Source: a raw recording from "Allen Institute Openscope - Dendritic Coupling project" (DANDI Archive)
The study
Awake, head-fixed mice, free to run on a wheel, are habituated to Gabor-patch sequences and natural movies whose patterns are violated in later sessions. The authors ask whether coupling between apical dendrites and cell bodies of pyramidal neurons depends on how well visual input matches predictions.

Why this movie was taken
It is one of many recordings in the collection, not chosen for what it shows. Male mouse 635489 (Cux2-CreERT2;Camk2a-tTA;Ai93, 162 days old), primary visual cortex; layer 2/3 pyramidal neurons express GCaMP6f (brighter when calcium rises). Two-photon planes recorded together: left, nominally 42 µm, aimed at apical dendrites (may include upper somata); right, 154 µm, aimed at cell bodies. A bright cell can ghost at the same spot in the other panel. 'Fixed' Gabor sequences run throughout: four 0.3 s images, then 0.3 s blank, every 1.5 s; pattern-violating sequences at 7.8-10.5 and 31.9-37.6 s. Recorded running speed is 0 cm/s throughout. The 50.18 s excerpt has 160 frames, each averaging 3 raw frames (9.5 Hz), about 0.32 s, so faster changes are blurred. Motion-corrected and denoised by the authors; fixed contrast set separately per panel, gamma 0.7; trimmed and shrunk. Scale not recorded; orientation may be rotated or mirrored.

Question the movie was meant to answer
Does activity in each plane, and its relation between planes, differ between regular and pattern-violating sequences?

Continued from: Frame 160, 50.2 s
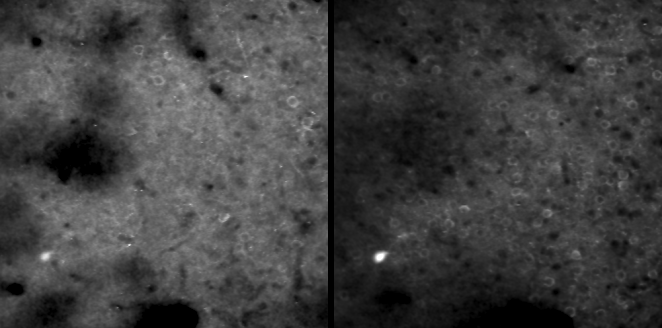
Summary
Layer 2/3 pyramidal neurons fire sparsely here, and each spike burst or dendritic spike admits calcium that GCaMP6f reports until it is cleared. Neuropil in both planes beats weakly, by about 2%, with each 1.5 s sequence. Several somata are locked to the sequence: an upper soma fires about 1.1 s into it at 1.6, 6.0, 7.6, 16.4, 22.4, 27, 30, 36.0, 37.6, 39.1 and 46.4 s, missing many cycles and changing partners. The deep soma beside the vessel shadow joins at 1.6, 16.4, 22.4, 27, 39.1 and 46.4 s, but different deep somata join at 30 and 36 s. A forked shallow dendrite, with no parent soma identified, is bright at 0.0 s and peaks at 17.7, 18.6, 42.3 and 45.5 s. A persistently bright deep soma surges with thin dendrites and one shallow branch. The stout process beside it, with a zigzag shallow branch, follows its own time course. Activity is low by 50.2 s.

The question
The movie answers this only partly, and does not establish a difference. Across the six violating sequences (7.8-10.5 and 31.9-37.6 s) the neuropil beat averages about 2%, as in regular ones. The recurring upper soma rises clearly in 5 of 6 violating and 11 of 27 regular sequences, with nearly equal mean size (permutation p = 0.9). A widespread shallow event at 9.2 s, in the first violating sequence, is the best candidate for surprise, but its main cluster recurs at 29.4, 42.3 and 47.7 s without one. The largest fork events occur during regular sequences. In earlier work with similar sequences, violation responses changed differently over days in somata and apical dendrites (PMC10860604); few trials, ghosting and untraced pairs leave that untestable here.

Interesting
First, somata are locked to the sequence, yet fork and cluster events show no detectable locking. Confidence is high for the recurring upper soma's timing (shuffle p < 0.001), but low for the dendrites, which have few events. It keeps firing in violating sequences, so the replaced image may not be its only driver. Reordering the images and showing grey screens would test this.

Second, the bright soma and the stout process were easily read as one cell. The process led the soma at 9.2 and 15.1 s, flared alone at 11.4 and 23.7 s, and stayed dim through soma surges at 21.5, 29.0 and 47.0 s. The zigzag branch tracks the process (r = 0.81) far better than the soma (0.18). Two neighbouring cells, each with its own shallow branch, are likely; one cell with independent branches is possible. A z-stack would decide.

Third, the fork's branch-wide events lack a matching soma. In layer 5 of mouse V1, nearly all tuft events were also seen at the soma (PMC6974354), so the parent probably lies outside both planes; an independent dendritic spike is only a guess. Tracing the arbor, then imaging its soma and tuft together, would separate these.

